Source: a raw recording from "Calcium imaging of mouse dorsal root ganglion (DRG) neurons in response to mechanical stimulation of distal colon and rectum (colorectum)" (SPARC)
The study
The authors image GCaMP6f in whole DRGs, ex vivo and still connected to the colorectum, to characterise how colorectal sensory neurons respond to mechanical and chemical stimuli and where they lie in thoracolumbar and lumbosacral ganglia.

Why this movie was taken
It is one of many routine recordings, not chosen for what it shows. L6 DRG, male mouse, 18 weeks, zymosan group; VGLUT2 sensory neurons express GCaMP6f (brighter when calcium rises). The file name gives the stimulus as mucosal shear, fluid flow along the colorectal lining; onset times are not recorded. Only a small share of a ganglion's neurons serve the colon. Top: widefield fluorescence, reduced in size. Bottom: same field, aligned, each spot's rise over its baseline relative to its surroundings (black none, white 4%), lightly smoothed in space and time, one contrast throughout. It hides field-wide changes; focus shifts, movement or drifting debris can light it up, and rings or crescents when tissue shifts are probably dust. 170 frames, one in 12 of 2039, so brief events can be missed. No time stamps (complete recordings of this series last about 30 to 35 s); scale unknown.

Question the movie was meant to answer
Do any neurons in this ganglion change their calcium signal during mucosal shear, and if so which, when and for how long?

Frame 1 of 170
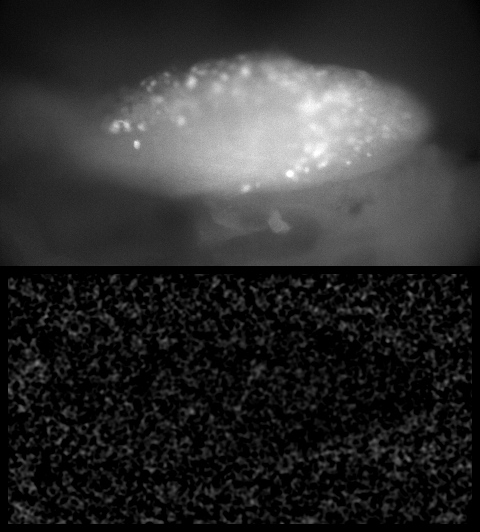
This L6 dorsal root ganglion holds the cell bodies of sensory neurons whose split axons run out to the periphery and into the spinal cord. The VGLUT2-lineage somata appear as bright round spots, crowded along the ganglion's margins and toward its blunt end. The smoother glow through the middle, continuing into the tapering end, is probably axon bundles plus out-of-focus cells.

When flow shears the colorectal lining, endings in or near the mucosa can be deformed, opening mechanically gated channels. If the depolarization reaches threshold, spikes travel along the axon, and those invading the soma open voltage-gated calcium channels. Calcium then binds GCaMP6f, which brightens within tens to hundreds of milliseconds and fades over a longer time, so a spike train should appear as a soma-sized rise. Zymosan, a yeast-wall irritant, is used in other work to sensitize colorectal afferents, but one ganglion cannot show that effect.

No neuron stands out as active now: the change map holds only faint, grainy fluctuation, inside and outside the ganglion alike. The bright somata therefore need not be firing; they may carry more GCaMP6f, have higher resting calcium or lie nearer focus. Few are expected to serve the colon, so most should stay silent.

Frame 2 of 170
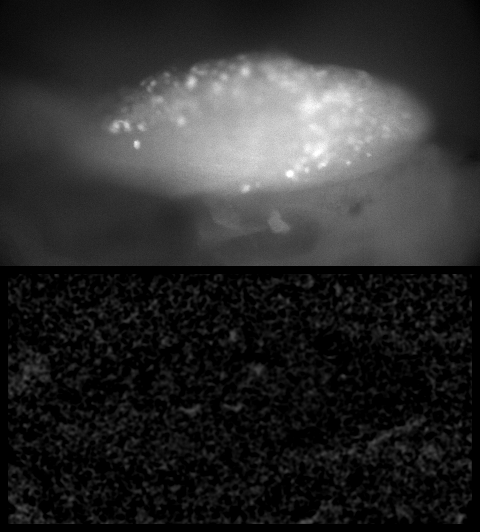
The ganglion's neurons remain quiet at this sensitivity: over this step, roughly a fifth of a second if the recording has the usual length, no soma makes a clear GCaMP6f rise. Two weak smudges, one near the somata of the upper margin and one deeper in the central glow, are barely above the surrounding grain. A neuron that had just begun firing should keep brightening or hold its signal over the next few frames, because calcium clears from a soma more slowly than it enters, so these two need that test before they count.

A faint streak along the ganglion's lower edge near the blunt end and small crescents over the central region are not soma-shaped, and the streak is already present in the first frame. The resolved somata do not move measurably between the two frames, so a tissue shift is unlikely; uneven background light on the tissue edge and dust fits better than calcium filling a cell body. Whether shear flow has begun cannot be told, so this silence is not yet a failure to respond.

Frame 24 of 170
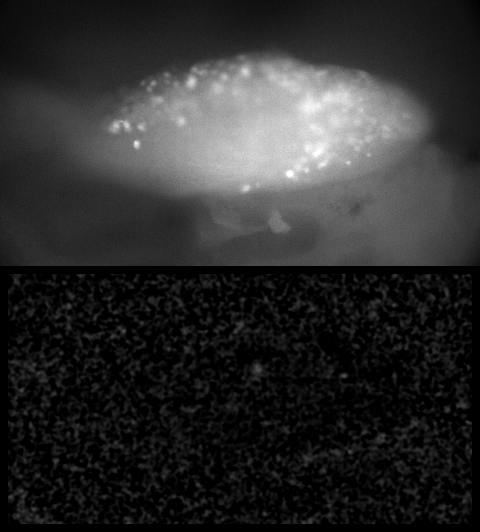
Most of the ganglion's neurons are still silent, but one possible weak responder is emerging beneath the upper group of somata. The deeper of the two earlier smudges faded, then returned as a compact, roughly soma-sized spot that has held at about 1% above baseline for some 2 s, if the recording has the usual length; the background grain never holds that level for as long. A neuron below focus could look like this if a few spikes let a little calcium into its soma, with out-of-focus glow diluting the GCaMP6f change. No distinct cell body is resolved there, so the source is probably deep, and its identity stays open.

The smudge near the upper margin fails the test: it flickers and changes shape instead of filling one soma. The lower-edge streak and a diffuse patch over the tapering end, outside the resolved somata, stay almost constant and weaken only at the end. The somata themselves keep their positions, so these two are better explained by background light than by firing or tissue movement. Nothing yet ties any signal to shear.

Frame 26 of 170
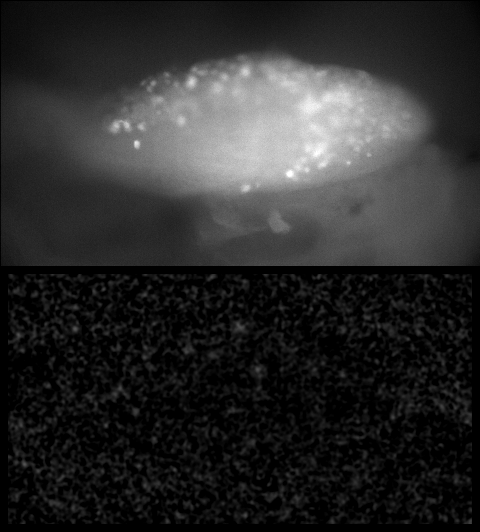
No neuron clearly begins to fire over this interval, roughly 0.4 s if the recording has the usual length, but the experiment itself probably changes state. The whole field dims abruptly just after its start, by about 2% over the ganglion and 6% over the tissue outside it. Calcium in neurons cannot explain a drop beyond the ganglion, so background light has been removed. In two distension recordings of this same ganglion the field dims in four similar blocks, matching the four pressure steps used in related work (PMC6513768). The dimming may therefore mark the start of shear flow, although no stimulus record confirms it.

The possible deep responder beneath the upper somata was already raised before this change and now looks slightly weaker, which a soma clearing calcium after a few spikes could show, though the drop is close to the grain. The lower-edge streak vanishes with the light, so it was lit tissue and not neural activity. The somata at the margins and blunt end remain silent, so no response can yet be assigned to shear.

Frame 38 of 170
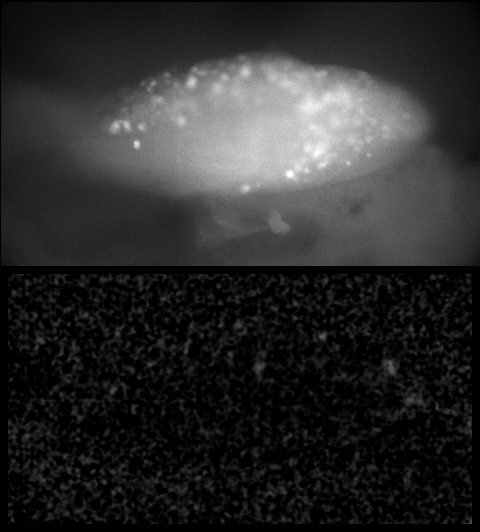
The possible deep responder keeps a weak GCaMP6f signal, so the dimming I read as perhaps calcium clearance was not the end of a transient. Beneath the upper somata the spot dips for about a frame, recovers to slightly over 1%, holds there for about 1 to 1.5 s if the recording has the usual length, then turns broader and softer. A neuron firing intermittent spikes could reload its soma this way; a small focus change is the alternative.

Three weaker, diffuse patches also rise. One at the upper margin toward the blunt end and one low in the blunt end begin within about half a second to a second of the field dimming; the first peaks near 1% and then slowly fades. In another shear recording of this ganglion the same two places brighten just after the same kind of dimming. Deep neurons excited at flow onset and then adapting would fit, and a lighting artefact should jump at once and stay. A third patch among the blunt-end somata grows over the last few frames, but it is much wider than any resolved soma, so at best it is a neuron far below focus. None resolves into one cell. Most neurons remain quiet.

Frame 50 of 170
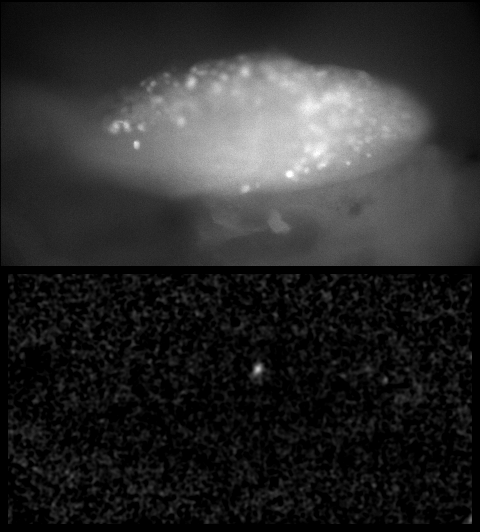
The candidate beneath the upper somata now behaves like a firing neuron: its GCaMP6f signal climbs nearly step by step from about 1% to roughly 3% above baseline, over about 2 s if the recording has the usual length, and is still rising. The signal stays in one place and tightens into a soma-sized spot. Such a slow ramp probably reflects repeated spikes invading the soma, each adding calcium through voltage-gated channels before the last load is cleared; a single spike would peak quickly and decay. Out-of-focus glow probably dilutes the true change.

My earlier view that focus drift might explain it now looks too cautious, because neighbouring somata show no matching change. The weaker signal before this was probably sparse firing.

The wide blunt-end patch fades without developing, and the diffuse one near it weakens too. Close by, but at a different place, a small compact spot appears and slowly brightens to nearly 1%; it needs to hold before it counts. The ramp beneath the upper somata begins about 4 s after the field dimmed. If that marked flow onset, this neuron answers late, and its earlier weak signal means some of its activity is not evoked by flow.

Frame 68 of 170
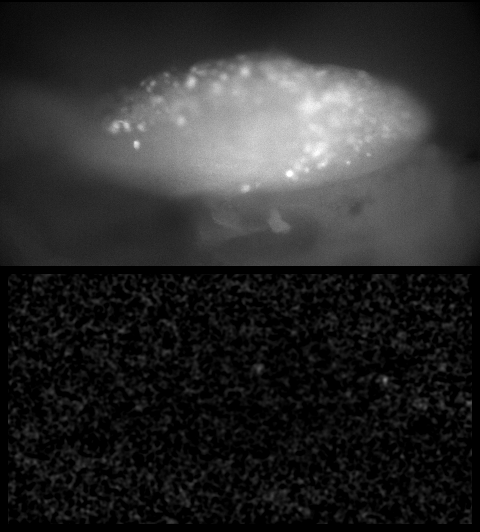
The neuron beneath the upper somata has probably stopped firing, or slowed greatly, and is clearing its calcium. Its GCaMP6f signal peaks at close to 4% about half a second into this interval, if the recording has the usual length, then falls in place, with a few pauses, to about 1% over the next 3 s. In related work GCaMP6f in L6 somata follows single spikes up to about 4 per second (PMC6513768), so a fall this slow probably reflects pumps working through the load, with late spikes refilling the soma during the pauses. A ramp, single peak and decay in one soma-sized spot strengthen the case for a burst over focus drift. Its end could mean adaptation, flow stopping or a spontaneous burst running out.

As it fades, the small spot among the blunt-end somata strengthens. It stays in exactly one place, well apart from the wide patch that came and went earlier, and holds at over 1% through the second half of the interval. The spot is as compact as a small soma, so a second neuron firing at a low, steady rate is now probable. Other somata stay quiet.

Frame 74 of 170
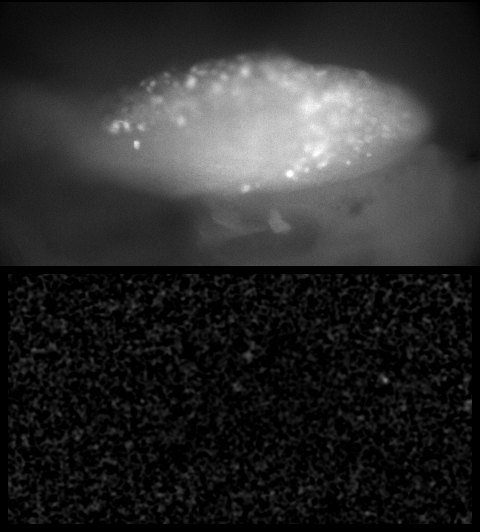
The neuron beneath the upper somata has finished its transient: its remaining GCaMP6f signal sinks into the grain within about half a second to a second, if the recording has the usual length, and does not recover. Calcium pumps have probably returned its calcium close to rest, with no new burst of spikes to reload it. As it ends, a faint new patch appears about two soma widths away, nearer the upper somata. That distance is too great for the same cell body, so if the patch grows it will be a different neuron.

The small blunt-end source is now credible as an active neuron. Its spot stays in one place for the whole interval, just over 1 s, and holds its highest level yet, about 1.5% on the map. Low-rate spikes in a small soma could hold calcium modestly raised like this. A bright cell's edge moving is unlikely, because the surrounding somata keep their positions. The ganglion's other neurons remain quiet.

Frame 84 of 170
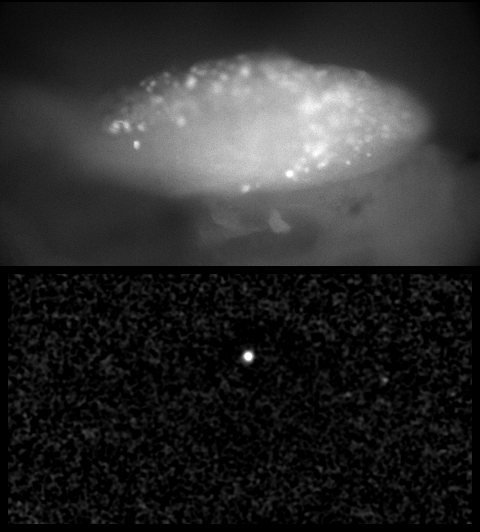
A second neuron beneath the upper somata is now firing strongly, and this is the clearest response so far. Its GCaMP6f signal stays faint for about a second, if the recording has the usual length, then climbs over the next second past the map's 4% ceiling; the fluorescence itself reaches about 7 to 8% above its surroundings. The rise is steeper than the earlier ramp, which suggests spikes arriving at a higher rate and loading calcium faster than pumps can remove it. One round spot brightens in place with no crescent and no matching change in neighbours, so tissue movement is unlikely.

This soma is the faint patch I declined to count, so that patch was probably early, sparse firing. It lies about two soma widths from the neuron that fired before, and both sources kept their positions throughout, so these are two cells firing in sequence.

The small blunt-end source holds near 1%, and other neurons stay quiet. The strong rise comes about 11 s after the field dimmed. In the other shear recording of this ganglion a soma at the same place fired about 10 s after the same dimming, and it stayed silent in two distension recordings. That pattern favours a response to shear, perhaps by a mucosal afferent, although onset is inferred.

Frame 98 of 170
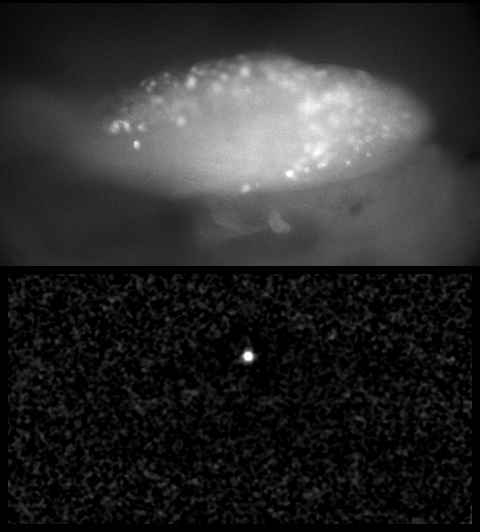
The second neuron beneath the upper somata is probably still firing, keeping its calcium high. Its signal stays at the map's 4% ceiling throughout, about 2.5 to 3 s if the recording has the usual length. The fluorescence itself shows a true plateau above that ceiling: it creeps up to about 9% above its surroundings in mid-interval and is still above 8% near the end, whereas its neighbour's earlier transient had fallen most of the way to baseline in a similar time. Continued spikes replacing the calcium that pumps remove would explain this. The uneven fringe is probably light scattered from below focus, though faint activity beside the cell cannot be excluded.

Sustained firing would suit a slowly adapting ending under continuing shear, but spontaneous activity fits too.

The small blunt-end source holds for about another second, then drops into the grain within about half a second and stays there. Having lasted some 9 s in one compact place, it probably was a neuron firing weakly whose spikes have now stopped. A weak spot between it and the central glow also fades, too faint to count.

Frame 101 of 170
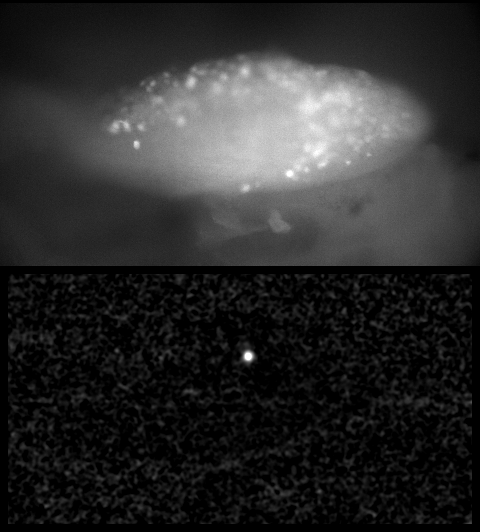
The responding neuron beneath the upper somata still holds high calcium, but its load may be starting to fall. Its GCaMP6f signal remains at or above the map's 4% ceiling at the centre, while the saturated core narrows slightly and the surrounding glow draws in over about 0.6 s, if the recording has the usual length. If the cell's spikes have slowed, pumps and mitochondria would now be removing calcium faster than new spikes deliver it, and the dimmer flanks would drop below the ceiling before the centre does. The change is small, so continued firing with ordinary flicker in the fringe is also possible; a real decline should carry on shrinking the core.

The uneven extensions around the cell have largely faded without forming a second soma, which weakens the idea of activity in a close neighbour. Elsewhere only grain-level fluctuation appears, so the other neurons give no detectable response.

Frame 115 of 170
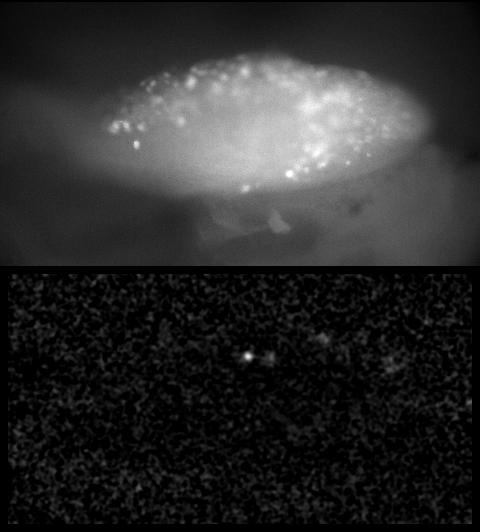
The strongly firing neuron beneath the upper somata is now clearing its calcium, so the narrowing I read cautiously last time was probably the start of decline. Its GCaMP6f signal stays at the map's 4% ceiling for about 1.5 to 2 s, if the recording has the usual length, while its saturated core shrinks, then drops below the ceiling over the last half second to a second; the fluorescence itself falls from about 7% to 4%. High calcium thus lasted roughly 6 s, longer than in its neighbour. Spikes have probably slowed or stopped, letting pumps catch up; adaptation or a finished spontaneous burst would fit. The field has not brightened again, so if the dimming marks flow, flow has not ended.

As this cell fades, three weak patches emerge almost together over about the last 1.5 s: one beside it, one nearer the upper margin and one among the blunt-end somata, where the wide patch of the early movie had been. They could be deep neurons recruited by a shared stimulus, but each is at most about 1.5%, and at least two are far wider than a resolved soma, so a slight focus shift could also light several sites at once. They need to become soma-shaped before they count.

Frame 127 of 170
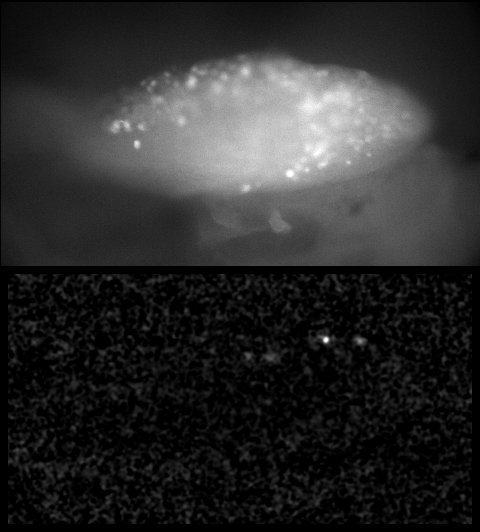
The strongly firing neuron beneath the upper somata is clearing most of its calcium. Its GCaMP6f signal slips only slightly at first, then falls in place from about 3% to about 1% across roughly 2.5 s, if the recording has the usual length, as expected if spikes have stopped or nearly so and no longer refill the soma.

A neuron at the upper margin, toward the blunt end, has begun firing. Within the broad patch there, a compact spot brightens over less than a second about midway, then stays bright and reaches the map's 4% ceiling. The added light is round, with no dark flank, and the ganglion moves by only a small fraction of a soma's width, so movement of a bright soma does not explain it. In a distension recording of this ganglion the same place also lit up strongly, so this neuron is probably not tuned to shear alone.

A weaker compact spot farther along that margin rises to about 2% and could be another responder. Neurons with different thresholds could be recruited in turn by continuing shear.

The patch beside the fading neuron stays diffuse, and the blunt-end patch sinks into the grain, so neither counts.

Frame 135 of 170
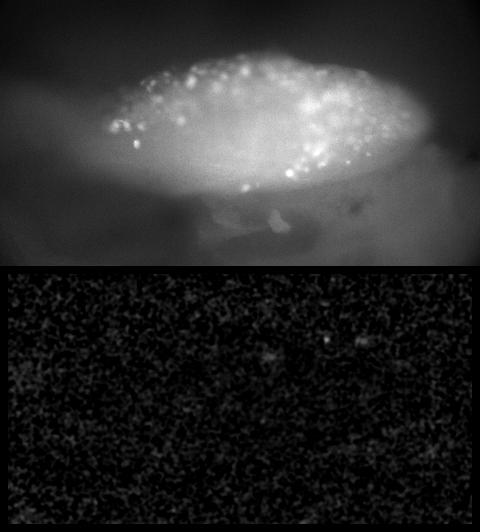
The neuron at the upper margin toward the blunt end is clearing its calcium, so its spikes have probably stopped or slowed greatly. Its GCaMP6f signal stays high briefly, then falls in place from about 4% to under 2% within roughly 1.5 s, if the recording has the usual length. A shorter burst probably explains why its signal was briefer than the deep neuron's; in isolated sensory neurons, pump-driven calcium recovery does not differ between small and large somata (PMC3481352).

The weaker spot farther along the margin dims before this neuron does, then holds near 1% as a more diffuse patch. That mismatch argues against shared tissue movement and leaves this source as a possible weak responder.

The deep neuron beneath the upper somata falls from about 1% to the grain, from slow calcium clearance or occasional spikes. The patch beside it stays broad as it fades, so it does not count.

At the very end the whole field brightens abruptly to its early level, outside the ganglion too. If the dimming marked flow, shear ends here, after the margin neuron had already begun to recover. Other neurons show no clear response.

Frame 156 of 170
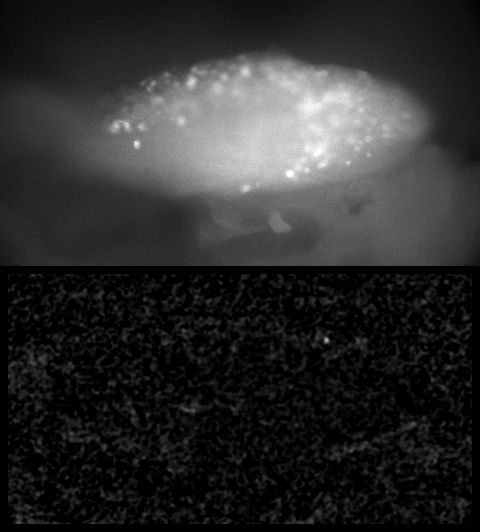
The deep neuron beneath the upper somata has finished clearing its calcium load: its residual GCaMP6f signal fades into the grain within about 1 to 1.5 s, if the recording has the usual length, and stays there. Its spikes have probably stopped, or are too sparse to outpace calcium removal.

The neuron at the upper margin is less settled. Its compact spot falls below 1%, returns weakly, dims again, then brightens to about 2% at the end. Short bursts could reload a small soma this way. The lower-edge streak, the patch over the tapering end and a thin crescent in the central glow return, but they came back together with the field's brightness, so background light explains them. The ganglion did shift slightly when the light returned, by less than a tenth of a soma's width, and then eased back over about 4 s. The final brightening develops as that shift vanishes, so movement is a poor explanation for it.

The weak source farther along the margin lingers near 1% for most of the interval, dipping once, which keeps it as a possible low-rate responder. If the brightening marked the end of flow, the margin neuron's renewed activity is coming after the stimulus.

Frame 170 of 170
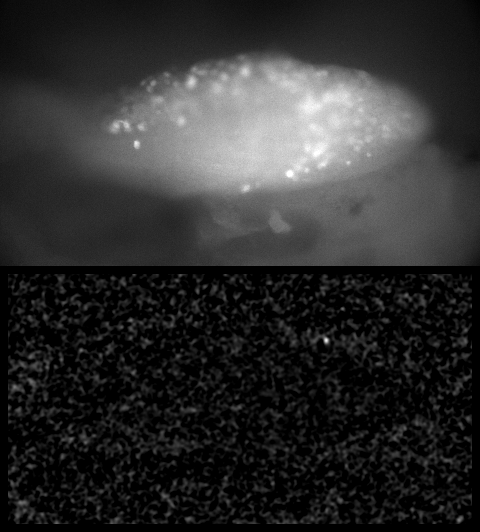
The neuron at the upper margin toward the blunt end is firing again as the recording ends. Its GCaMP6f signal rises from about 2% to the map's 4% ceiling within about half a second to a second, then stays high in one compact spot for roughly 2 s, if the recording has the usual length. Repeated spikes could be replacing calcium as fast as pumps remove it. The lower-edge streak stays steady and the ganglion has settled to within a small fraction of a soma's width, so movement is unlikely.

If the field's brightening marked the end of flow, this burst starts about 3 to 4 s afterwards: discharge outlasting the stimulus, a response to flow being withdrawn, or spontaneous firing would all fit.

The deep neurons beneath the upper somata stay silent. The weak source farther along the margin holds about 1% for some 2 s, then fades.

Overall, two neighbouring deep neurons fired one after the other and a margin neuron fired twice. A small blunt-end neuron was probably active at low rate, and the second margin source possibly was. The deep neuron with the strong plateau is the best candidate for a shear response; the margin neuron's last burst is the weakest.

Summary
Sensory neurons in this L6 ganglion carry signals from peripheral endings to the spinal cord. When spikes invade a soma, calcium enters and GCaMP6f brightens; pumps then clear it. Times assume a 30 to 35 s recording, about 0.2 s per movie frame.

Most neurons stayed silent. Beneath the upper somata, one deep neuron was weakly raised from the start, ramped to nearly 4% at about 10 s (frame 52) and faded by about 15 s. A second soma, about two soma widths away, rose steeply at about 16 s (frames 79 to 84), reached about 9%, held for several seconds and recovered by about 27 s. A small blunt-end source was probably active at low rate from about 9 to 18 s (frames 43 to 89). A neuron at the upper margin fired at about 24 to 27 s and again from about 31 s to the end.

The whole field, including tissue outside the ganglion, was dimmer in frames 25 to 134. The lower-edge streak, tapering-end patch and crescents follow this light, so they are neither firing nor tissue movement. Similar dim blocks occur once in another shear recording of this ganglion and about four times in its two distension recordings, like the four 5 s pressure steps of related work (PMC6513768). They probably mark the stimulus. A shear recording from another ganglion lacks them, and here the light partly returned in frames 65 to 100, so this is an inference.

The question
Partly answered. Yes, a few neurons change calcium. The clearest is the second deep soma: faint from frame 74, at the map's ceiling from about 82 to 114, near baseline by about 137. It began about 10 to 11 s after the dimming; a soma at the same place did so about 10 s after it in the other shear recording and was silent in both distension recordings. It is the best candidate for a shear response, probably a mucosal afferent. Its neighbour (frames 14 to 69, peak 52) was already raised before the dimming. The margin neuron was active in about frames 119 to 136 and 153 to 170; its place also lit up during distension. The blunt-end source is probable, a second margin source (from about 118, 1 to 2%) possible. Broad patches do not resolve into cells. Stimulus timing is inferred and there is no no-flow control, so causation is not shown.

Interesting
1. Two neighbouring somata fired in sequence (frames 52 and 84 to 114). Confidence is high that they are two cells. Chance or different thresholds could explain the order; coupling through satellite glia, which rises in chemically induced colitis (PMC4602093), is a low-confidence alternative. Repeated trials with a gap-junction blocker would test it.

2. The strong deep neuron answered about 10 s into the presumed flow in two recordings. Its ending may lie where flow deforms the lining late, or need accumulated strain. Confidence is moderate, from two trials. Recorded flow onset with mapping of its receptive field would test this.

3. Weak diffuse patches at the upper margin and low in the blunt end rose within about a second of the dimming (frames 27 to 40), as in the other shear recording, then faded. They could be deep, adapting onset responders or a focus change. Confidence is low to moderate; imaging deeper planes would decide.

4. The margin neuron's last burst (frame 153 on) began about 3 to 4 s after the field brightened. After-discharge, a response to flow withdrawal or spontaneous firing would fit. Confidence is high that it is real activity and low for the cause. Longer recordings with no-flow controls would separate these.

